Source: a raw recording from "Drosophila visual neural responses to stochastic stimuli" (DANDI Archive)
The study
The authors image neurons of the motion-detection circuit in the optic lobe of living fruit flies during visual stimulation. They alter ion channel expression in single cell types to ask how the timing of inputs to the direction-selective T4 and T5 cells relates to speed tuning.

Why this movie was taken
It is one of many recordings, made to measure activity of individual cell types with and without such manipulations. This female fly carries RNAi against the potassium channel slowpoke in Tm3, an excitatory medulla input to T4. Tm3 neurons express GCaMP6f (brighter when calcium rises), imaged by two-photon at 930 nm. The label includes "Axons"; no structure is marked in the frames. One fluorescence panel; scale not recorded. The clip is an excerpt (raw frames 2535-3314 of 11577), 4 averaged per frame, about 0.31 s apart, 0 to 59.69 s, assuming the stated 13 Hz (a series header says 3 Hz). Averaging hides faster changes. The stimulus shown and its times are not stored. Stored frames appear motion-corrected, so jumps or black margins can be artefacts; stripes or uniform flicker are probably stray stimulus light. Smoothing is 1 px and contrast is fixed; bleaching is uncorrected.

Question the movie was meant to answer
How does calcium in Tm3 neurons with slowpoke RNAi vary over time and place during a visual stimulus session?

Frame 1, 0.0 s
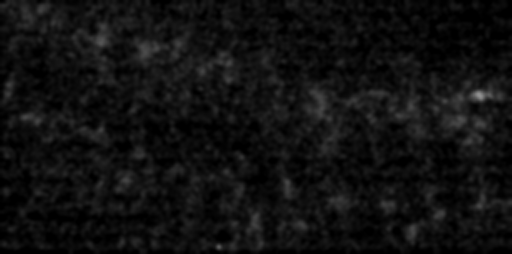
Tm3 neurons are resting at low calcium, or only weakly active, in this first frame. GCaMP6f is dim in most of the neuropil, and only scattered patches stand out. These patches fall into two loose, uneven rows with a darker zone between them, and one compact spot in the upper row is clearly brighter than the rest. The patches are probably swellings of Tm3 arbors or terminals belonging to different columns, and the two rows may be separate layers, but nothing is marked, so the layer is a guess. A single frame also cannot separate higher calcium from denser or better-labelled neurites.

Tm3 cells are columnar neurons of the medulla. In other work, they receive strong input from the lamina neuron L1, depolarize when light increases, and release acetylcholine onto T4 dendrites in medulla layer 10. T4 compares this fast input with signals of different timing from neighbouring columns to compute motion direction.

Slowpoke is a BK-type potassium channel opened by calcium and depolarization, and it normally helps the membrane repolarize. Knocking it down may change how large or how long Tm3 responses are, and so T4's speed tuning. The movie can show which Tm3 processes raise calcium, and whether they do so together, though averaging limits it to slow kinetics.

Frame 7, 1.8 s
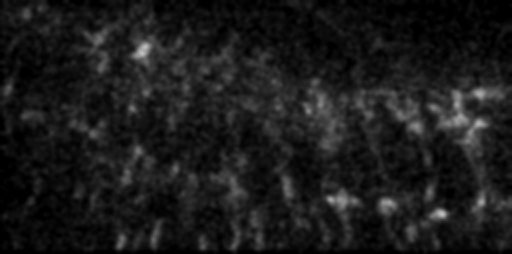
Tm3 neurons raise their calcium in many columns at once, in two steps. A first, modest rise over about 0.6 s falls back by 0.9 s, then a stronger one builds through 1.8 s. GCaMP6f brightens in the branched arbors of the upper row and the compact swellings of the lower row within the same averaged frames, so no travel between them can be resolved. Part of the first rise may be stray light, because the darker tissue brightened too. In the second, the arbors brighten well beyond their surroundings, which fits calcium better, though a small focus shift could add to it.

Thin neurites now link some upper arbors to the lower swellings, supporting the idea that the rows are layers crossed by the same columnar cells. The shared timing probably reflects common visual drive, perhaps a brightening through L1. Without a control, slowpoke's contribution cannot be judged.

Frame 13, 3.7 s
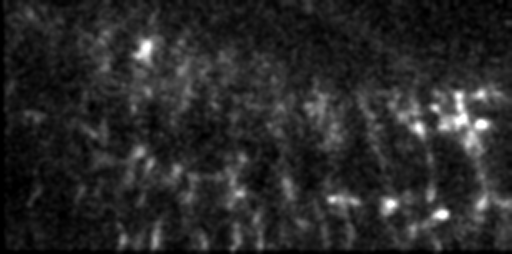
Tm3 neurons are cycling their calcium up and down rather than holding the earlier rise. GCaMP6f falls by 2.2 s, recovers through 2.5-2.8 s, drops again by 3.1-3.4 s, then jumps within one averaged frame to its strongest level yet at 3.7 s. The upper arbors and lower swellings rise and fall together, as does the isolated bright spot at the far end of the upper row, so distant columns probably share a repeated visual drive. The earlier two-step rise now looks like part of this series of pulses, although averaging could disguise faster flicker.

The latest rise is uneven: arbors and swellings in the columns opposite that spot gain most, while many others change little. Those columns may receive stronger input, or simply be better labelled or in focus. The dark tissue brightens slightly too, so stray light or movement may contribute. Neurites joining the two rows now show more continuously, strengthening the layer interpretation. The quick falls show that calcium can still clear between pulses despite slowpoke RNAi, but not whether clearance is slowed.

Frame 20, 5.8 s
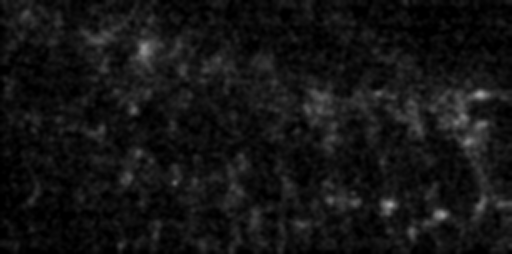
Tm3 neurons keep their calcium high for one more cycle, then fall together to their lowest level since the brief trough at 0.9 s. GCaMP6f peaks at 4.0 s, dips at 4.3 s, recovers through 4.9-5.2 s, and drops steeply by 5.8 s. Upper arbors, lower swellings and the distant bright spot all follow this sequence, supporting shared input over independent activity in each column. The repeat, with peaks about 1.2 s apart, probably reflects changing visual drive, and the last fall a withdrawal of excitation, perhaps a darker phase acting through L1.

The fall takes about 0.6 s, so slowpoke knockdown has not prevented recovery, though GCaMP6f's own decay and the averaging limit any estimate of its speed. The lower swellings remain distinct while the arbors and linking neurites fade. That could mean slower calcium clearance in the swellings, but denser labelling is as likely. The surrounding tissue darkens too, so lost stray light or a focus shift may exaggerate the drop.

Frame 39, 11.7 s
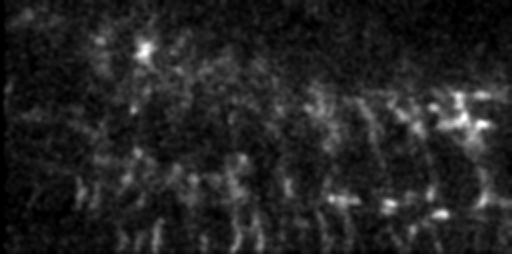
Tm3 neurons go quiet for several seconds, then raise their calcium again across many columns. The 5.8 s trough was not the bottom: GCaMP6f keeps fading until arbors and swellings almost merge with the background by about 7.1 s, stays there to 10.2 s, starts back at 10.5 s and is strong by 11.7 s. The lull far outlasts the earlier one-second cycles, so visual drive was probably weak or absent, then resumed, perhaps with a brightening.

The lower swellings fade almost completely too, so dense labelling alone does not explain why they stood out at 5.8 s; residual calcium or indicator decay is now likelier. One spot in the upper row stays visible throughout, suggesting a higher resting signal there.

At 11.7 s, as in the first bout, neurites continue beyond the lower row, so this layer is probably not where these cells end; they may be Tm3 axons, since Tm cells in other work cross the medulla and run through the chiasm to the lobula [PMC6797552]. Slowpoke's contribution remains untested.

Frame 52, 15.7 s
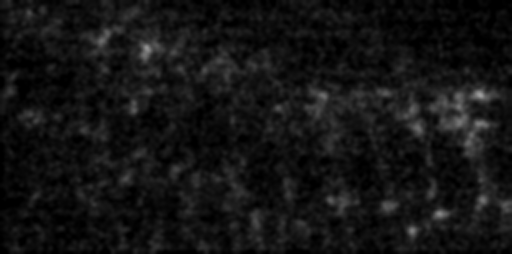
Tm3 neurons keep cycling their calcium at a raised level for over three seconds, then lose much of it together. GCaMP6f peaks near 12.6, 13.5-13.8 and 14.8-15.1 s, with dips to about half the full response at 13.2 and 14.2-14.5 s, before falling steeply by 15.7 s. The same arbors and swellings lead throughout, so the active set of columns looks stable. Peaks a little over a second apart repeat the pace of the first bout, as if brightness were again changing within it.

This fall resembles the one at 5.8 s, about ten seconds earlier. The cells may therefore be following repeated stimulus epochs separated by weak drive. Two cycles are too few to be sure.

The isolated upper spot dims strongly too, so it is responsive rather than simply constantly bright. The neurites beyond the lower row fade most completely, while the compact swellings remain faintly visible, as at 5.8 s; they may hold residual calcium or more indicator. The background darkens and some patches change shape, so stray light or a focus shift may add to the drop. Calcium again falls within about 0.6 s despite slowpoke RNAi.

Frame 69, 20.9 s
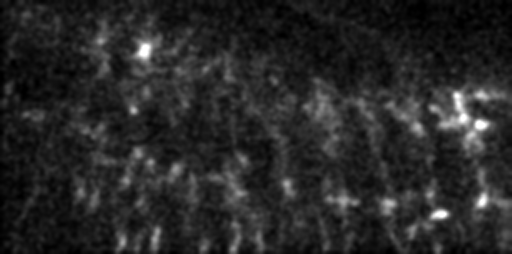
Tm3 neurons sink into another quiet period of about four seconds, then fire up their calcium across many columns in under a second. GCaMP6f keeps fading after 15.7 s, stays near background from 17.5 to 20.0 s, then returns strongly by 20.9 s in upper arbors, lower swellings and the neurites beyond them. Strong activity has now resumed twice at roughly ten-second spacing, which strengthens the case for alternating epochs of strong and weak visual drive, although the stimulus itself is not recorded.

One upper spot beside the most active arbors persists through the lull yet gains little now, so it probably reflects dense indicator or high resting calcium. Its neighbouring branches were almost invisible and now outshine it, pointing to a real calcium rise. The surrounding tissue brightens too, and some details sharpen, so stray light or focus may contribute. With slowpoke knocked down, Tm3 still returns to low calcium between bouts.

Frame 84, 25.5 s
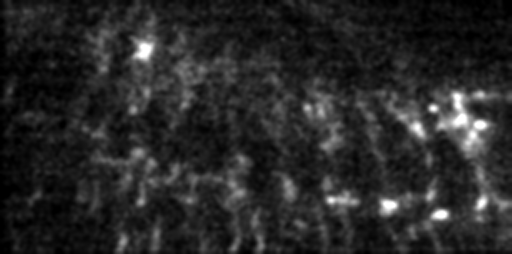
Tm3 neurons sustain this bout for more than four seconds, with calcium rippling instead of returning to rest. GCaMP6f stays high at 21.5 s, sags in arbors and swellings alike at 22.5 s, rebuilds to its strongest level so far around 24.0 s, eases at 24.6 s and is strong again at 25.5 s. Even the 22.5 s dip leaves the main arbors well above the preceding lull. Drive therefore probably fluctuates within an epoch, as when light and dark alternate across each column's receptive field, and calcium does not fully clear between peaks. The background also dims at 22.5 s, so less stray light may deepen that dip.

One lower swelling near the most active arbors, and the upper arbor of a neighbouring column, end clearly brighter than at 20.9 s, while the other nearby swellings and the neurites beyond gain little. Some columns may simply be driven later in the epoch, calcium may accumulate there, or focus may have shifted slightly. Loss of slowpoke could favour build-up, though nothing here shows that it does.

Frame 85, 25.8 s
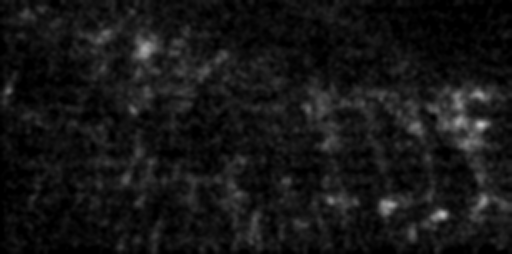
Tm3 neurons lose much of their calcium together, ending this bout. Between two successive averaged frames, GCaMP6f drops by roughly half to four fifths of its rise above rest in the upper arbors, lower swellings, neurites beyond them and the distant isolated spot. Similar falls came near 5.8 and 15.7 s, so a third at the same ten-second spacing makes repeated stimulus epochs the likeliest explanation, with excitatory drive probably withdrawn across many columns at once.

The lower swellings near the most active arbors still stand out but have dimmed greatly, so any calcium build-up there was mostly short-lived; what remains may be residual calcium or denser indicator. Apparent clearance within about 0.3 s approaches GCaMP6f's own decay, so the true calcium fall could be faster still. The background darkens far less than the arbors, so lost stray light can explain only a small part of the drop. Slowpoke knockdown does not visibly prevent recovery, but without controls a subtler slowing cannot be excluded.

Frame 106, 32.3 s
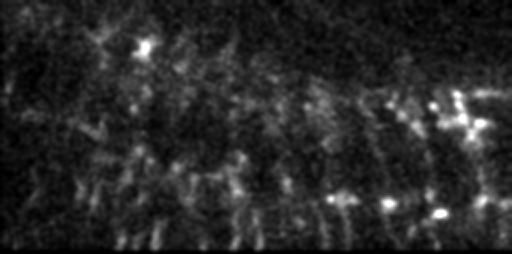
Tm3 neurons clear the calcium left from the last bout, stay quiet for about three seconds, then become active again across many columns. GCaMP6f is near background from 27.1 to 30.2 s, starts back at 30.5 s, builds through small pulses near 30.8 and 31.7 s with dips at 31.1 and 32.0 s, and jumps at 32.3 s in arbors, lower swellings and the neurites beyond them. This is the third return at ten-second spacing, so repeated epochs of visual drive remain the likeliest cause.

Between 31.4 and 32.3 s the arbors and swellings brighten strongly while the dark gaps between them change about a tenth as much. That favours calcium entry over stray light, although sharper detail leaves room for some focus change. The stepwise build-up may reflect calcium summing over successive excitatory inputs.

The lower swellings had almost vanished by 28.0 s, so their glow at 25.8 s was probably mostly residual calcium. With slowpoke knocked down, Tm3 still resets between bouts and responds strongly again, with no obvious run-down.

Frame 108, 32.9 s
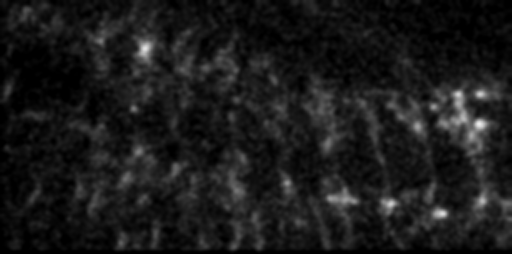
Tm3 neurons partly let their calcium fall soon after the bout resumed, without returning to rest. The lower swellings and the neurites beyond them already lose GCaMP6f signal by 32.6 s, while the most active upper arbors and the distant isolated spot largely hold until then and dim by 32.9 s. Both layers stay well above the preceding lull, so this is probably a trough within a stimulus epoch, like the one at 22.5 s, as drive from L1 briefly weakens.

The staggered fall could mean that calcium clears sooner in the lower swellings than in the arbors, the opposite of the lingering suggested earlier, but a single step of about 0.3 s is weak evidence. Tissue movement is a strong alternative: thin neurites joining the two layers become clearer in two columns just as their arbors fade, and the main arbor changes shape. A uniform calcium fall would not do that, so part of this dimming is probably a focus shift.

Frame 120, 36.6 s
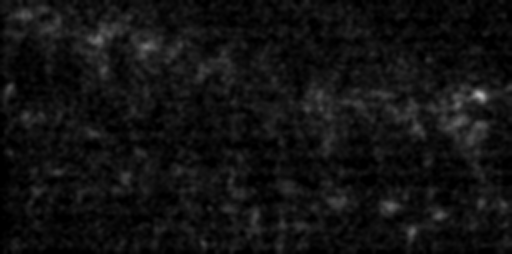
Tm3 neurons pass through three more calcium pulses and then fall quiet, closing the fourth bout. GCaMP6f rebuilds from the 32.9 s trough to peaks near 33.2, 34.2 and 35.4 s, with dips at 33.8 and 34.8 s, then drops steeply by 36.0 s and fades further by 36.6 s. Falls near 5.8, 15.7, 25.8 and now 36.0 s make regular stimulus epochs very likely, with the pulses, about 1.1 s apart, probably following brightness changes within an epoch.

Arbors and lower swellings dip and recover nearly together here, so the staggered fall at 32.6 s was probably movement, not faster clearance in one layer. By 36.6 s the neurites beyond the lower row are almost lost and the swellings only faint, while the persistent upper spot again outlasts its neighbours, as expected of dense indicator or high resting calcium. The fast drop followed by a slower fade fits withdrawn drive plus indicator decay, although the background darkens and the main arbor changes shape, so stray light or focus may contribute. Any slowing from slowpoke loss remains unresolved.

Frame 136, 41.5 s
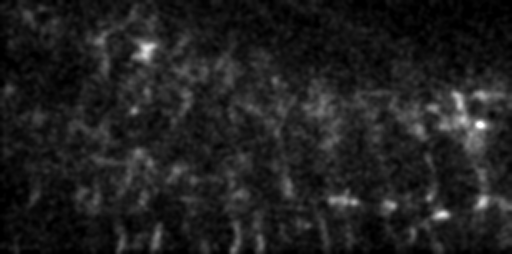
Tm3 neurons finish clearing calcium from the fourth bout, rest for about three seconds, then become active again in many columns. GCaMP6f is near background from 37.2 to 40.0 s, rises weakly by 40.6 s, falls most of the way back at 40.9 s, and climbs to over half its usual full response by 41.5 s. This fourth return keeps the roughly ten-second rhythm, so repeated epochs of visual drive remain the best explanation. The false start resembles the first, short-lived rise of the opening bout, as if drive began with a brief brightening.

The most active upper arbors rise a little more than the lower swellings at 40.6 s, whereas the swellings and the neurites linking and continuing beyond them have caught up by 41.5 s. Calcium may build later in the deeper processes as inputs sum, but a small focus shift could also reveal them. The gaps between arbors stay dark, favouring calcium entry over stray light.

The persistent upper spot settles at the level it held in earlier lulls, still about twice as bright as its resting neighbours, as expected of dense indicator or high resting calcium. Slowpoke knockdown still permits recovery between bouts.

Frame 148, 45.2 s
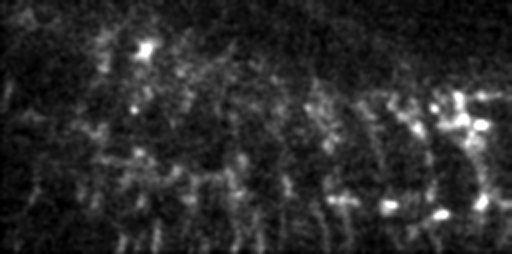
Tm3 neurons build their calcium up in steps during this fifth bout, with each recovery reaching higher than the last. GCaMP6f dips at 42.2 s, recovers through 42.8-43.4 s, falls back sharply at 43.7 s to about half its full response, then climbs through 44.3-44.6 s to its strongest level of the bout at 45.2 s. Each trough stays a little above the one before, so excitation probably arrives before calcium and indicator have fully recovered and responses sum; increasing visual drive could look the same.

Upper arbors, lower swellings and the distant isolated spot dip and recover together, which weakens the idea of a later build-up in the deeper processes. The gain is concentrated in the already active arbors and their nearby swellings, while some neurites beyond the lower row end little brighter than at 41.5 s. With the gaps between arbors still dark, this favours local calcium entry over stray light, though focus may contribute. Slowpoke loss could promote summation by slowing repolarization, but this movie cannot test that.

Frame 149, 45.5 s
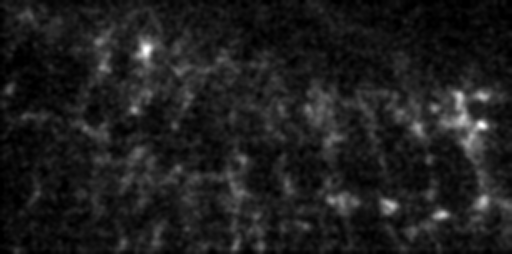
Tm3 neurons lose much of their calcium together right after the strongest peak of this bout. GCaMP6f drops within one averaged frame in the upper arbors, lower swellings, linking neurites and distant isolated spot. Excitatory drive has probably weakened across many columns. Earlier bouts ended near 5.8, 15.7, 25.8 and 36.0 s, so this is about when the fifth should end, but one step cannot separate that from another trough within the bout.

The loss is fairly even: the main arbors, the compact swellings and the linking neurites each give up roughly 45-60% of their rise above rest, with the arbor next to the most active column near the top of that range. Only the isolated spot holds clearly more, and it was bright enough at the peak for display clipping to hide part of its fall. Such uniformity fits a shared loss of input better than a focus shift, though small changes in outline leave room for one. The summed calcium suggested at 45.2 s is quickly reversible, so slowpoke knockdown does not lock Tm3 in a high-calcium state.

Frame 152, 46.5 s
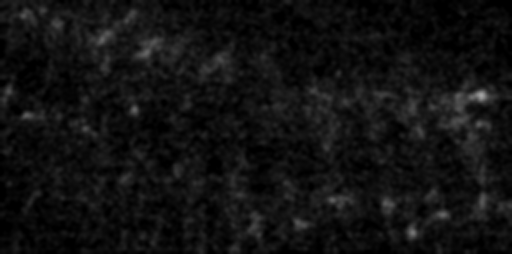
Tm3 neurons keep clearing calcium without a rebound, so the drop at 45.5 s was the end of the fifth bout rather than another trough within it. GCaMP6f falls steeply again by 45.8 s in the main arbors, the lower swellings and the isolated spot, then fades more slowly through 46.5 s. Earlier troughs in this bout were refilling within about 0.6 s. The end again fits the ten-second rhythm, with excitatory drive probably withdrawn and the slower tail reflecting calcium clearance plus indicator decay.

The persistent upper spot barely dims while the arbor beside it nearly disappears, again suggesting dense indicator or high resting calcium there. One small swelling just beyond the lower row behaves likewise: it holds nearly steady and so stands out as its neighbours fade, making it a second weakly responsive, persistently bright element. The other lower swellings remain only faintly visible, and the neurites beyond them are largely lost. Any slowing from slowpoke knockdown still cannot be judged without controls.

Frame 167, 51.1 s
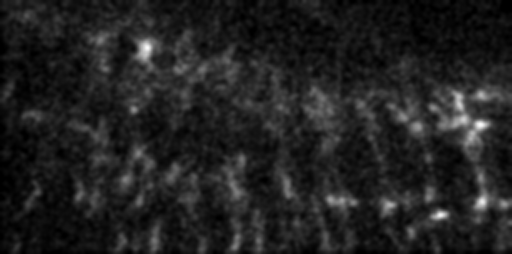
Tm3 neurons complete another quiet period of about three seconds, then raise their calcium again across many columns. GCaMP6f stays near background from 47.4 to 50.2 s, rises by 50.5 s, slips back at 50.8 s and climbs steeply by 51.1 s. This fifth return keeps the roughly ten-second rhythm, so repeated epochs of visual drive remain the best explanation. It also repeats the false start of the previous bout, suggesting that epochs open with a similar brief drive.

In the most active column, the upper arbor is already bright at 50.5 s, whereas its linking neurite and lower swelling gain most by 51.1 s. The same order appeared at 40.6-41.5 s, which revives the idea that deeper processes build calcium later there. However, neurites beyond the lower row elsewhere are already visible at 50.5 s, so it is not a uniform delay, and a focus shift could still contribute. The persistent upper spot gains little beside arbors that now outshine it, while gaps stay dark, favouring local calcium entry. Slowpoke knockdown still allows full resets between bouts.

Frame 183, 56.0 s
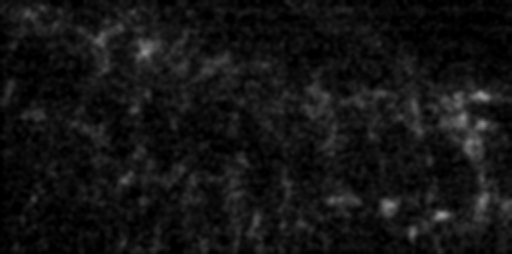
Tm3 neurons pass through two strong, nearly equal calcium peaks separated by a deep trough, then lose most of their calcium together and end the sixth bout. GCaMP6f swings between 51.4 and 52.6 s, climbs to a first peak at 53.2 s, falls by more than half at 53.8 s, recovers by 54.5 s, stays near maximum to 55.4 s and has collapsed by 56.0 s. The fall at 53.8 s and the refill within about 0.6 s mean that calcium did not simply accumulate to the end; fluctuating visual drive explains the sequence better. The final fall again fits the ten-second rhythm, probably marking withdrawn excitation.

The most active arbors and nearby lower swellings rise and fall together through both peaks, which weakens the idea of a consistent later build-up in deeper processes. By 56.0 s linking neurites and those beyond the lower row are largely lost, while some swellings and the persistent upper spot remain, probably through residual calcium or dense indicator. Slowpoke knockdown still permits rapid recovery, but slower kinetics cannot be excluded.

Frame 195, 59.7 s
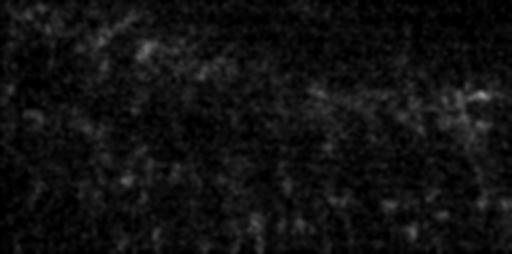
Tm3 neurons clear what calcium remains from the sixth bout and then rest until the clip ends. GCaMP6f is almost at its resting level by 56.3 s, returns faintly at 56.6-56.9 s to about a tenth of a full response, mainly in the most active arbor and the neurites beyond the lower row, and stays near background from 57.8 to 59.7 s. The drop by 56.0 s was therefore the end of the bout. Earlier lulls ended near 10.5, 20.6, 30.5, 40.3 and 50.5 s, so silence here fits the ten-second rhythm, and drive would next be expected just after the clip.

The faint return may be a little residual drive, or a slight change in focus. The lower swellings lose most of their glow by 56.3 s, so much of it at 56.0 s was probably residual calcium; one then remains slightly clearer than its neighbour until 57.2 s. The persistent upper spot hardly changes, as expected of dense indicator or high resting calcium. Tm3 with slowpoke RNAi thus responds and resets repeatedly; whether this tail is prolonged needs matched control flies.

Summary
Tm3 neurons cross the medulla in columns. In other work, they are excited through L1 when light increases and drive T4 in layer 10, with acetylcholine as the likely transmitter [PMC5435463]. Here, with slowpoke knocked down, Tm3 calcium alternated between about 5 s of activity and 5 s of rest. Bouts began at 0.3, 10.5, 20.6, 30.5, 40.3 and 50.5 s. They ended near 5.8, 15.7, 25.8, 36.0, 45.8 and 56.0 s, after which GCaMP6f sank to near background (59.7 s).

Upper arbors, lower swellings and neurites beyond them, probably successive levels of the same cells, rose and fell together with no consistent lag at this frame rate. Shared visual drive in repeated epochs is therefore likelier than independent activity. Within bouts, calcium pulsed, often every 1.1-1.2 s, probably as brightness changed. Most bouts built up over seconds, but the third was strong within 0.6 s, and the sixth had two equal peaks (53.2 and about 55 s) around a deep trough (53.8 s), so fluctuating drive fits better than steady summation. These times would stretch about fourfold if 3 Hz is the true rate, though the almost exactly ten-second period favours 13 Hz.

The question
The movie answers this partly. In time, Tm3 calcium follows six bouts ten seconds apart, with no obvious run-down. In place, many columns respond together but unequally. At 32.3 s the strongest arbors, nearby swellings and the isolated spot at the other end of the upper row stand out. At 45.5 s these partly remain as the bout ends, and at 0.0 and 59.7 s most processes are near background. The dark tissue changes by only about 4% as much as the strongest arbors and the image hardly shifts, so stray light and sideways movement are minor; small focus changes remain possible. Stimulus times are missing, so the drive is inferred. Two other knockdown flies and one fly overexpressing slowpoke in Tm3 show the same ten-second alternation, which supports a common stimulus schedule. The fall after a bout looks no slower here than in the overexpressing fly, but averaging hides fast kinetics and these are single flies with different tissue in view. The one fly labelled as a control shows no clear alternation in its excerpt, so slowpoke's effect remains untested.

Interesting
First, one compact spot beside the most active arbors stays visible through the lulls (0.0, 59.7 s) and gains less than its neighbours. A small swelling just beyond the lower row behaves similarly (46.5 s). Both could hold dense indicator or high resting calcium. I am confident they persist, but not why. A calcium-insensitive red marker co-expressed in Tm3 would separate these.

Second, a few columns respond far more strongly than others, and repeatedly (32.3, 45.5 s). Their receptive fields may be better stimulated, or knockdown and labelling may vary between cells. I am moderately sure the unevenness is partly functional, because the arbors nearly vanish at rest. Mapping receptive fields alongside a red marker and slowpoke staining would test this.

Third, as bouts end, the upper arbors and lower swellings fade at nearly the same rate, whereas the neurites beyond them fade sooner (15.7, 56.0 s). Calcium may clear faster in thin axons, with or without slowpoke. My confidence is low, because those neurites are dim and easily lost. Fast volumetric imaging of calcium and voltage, in knockdown and control flies, would compare decay in each compartment.

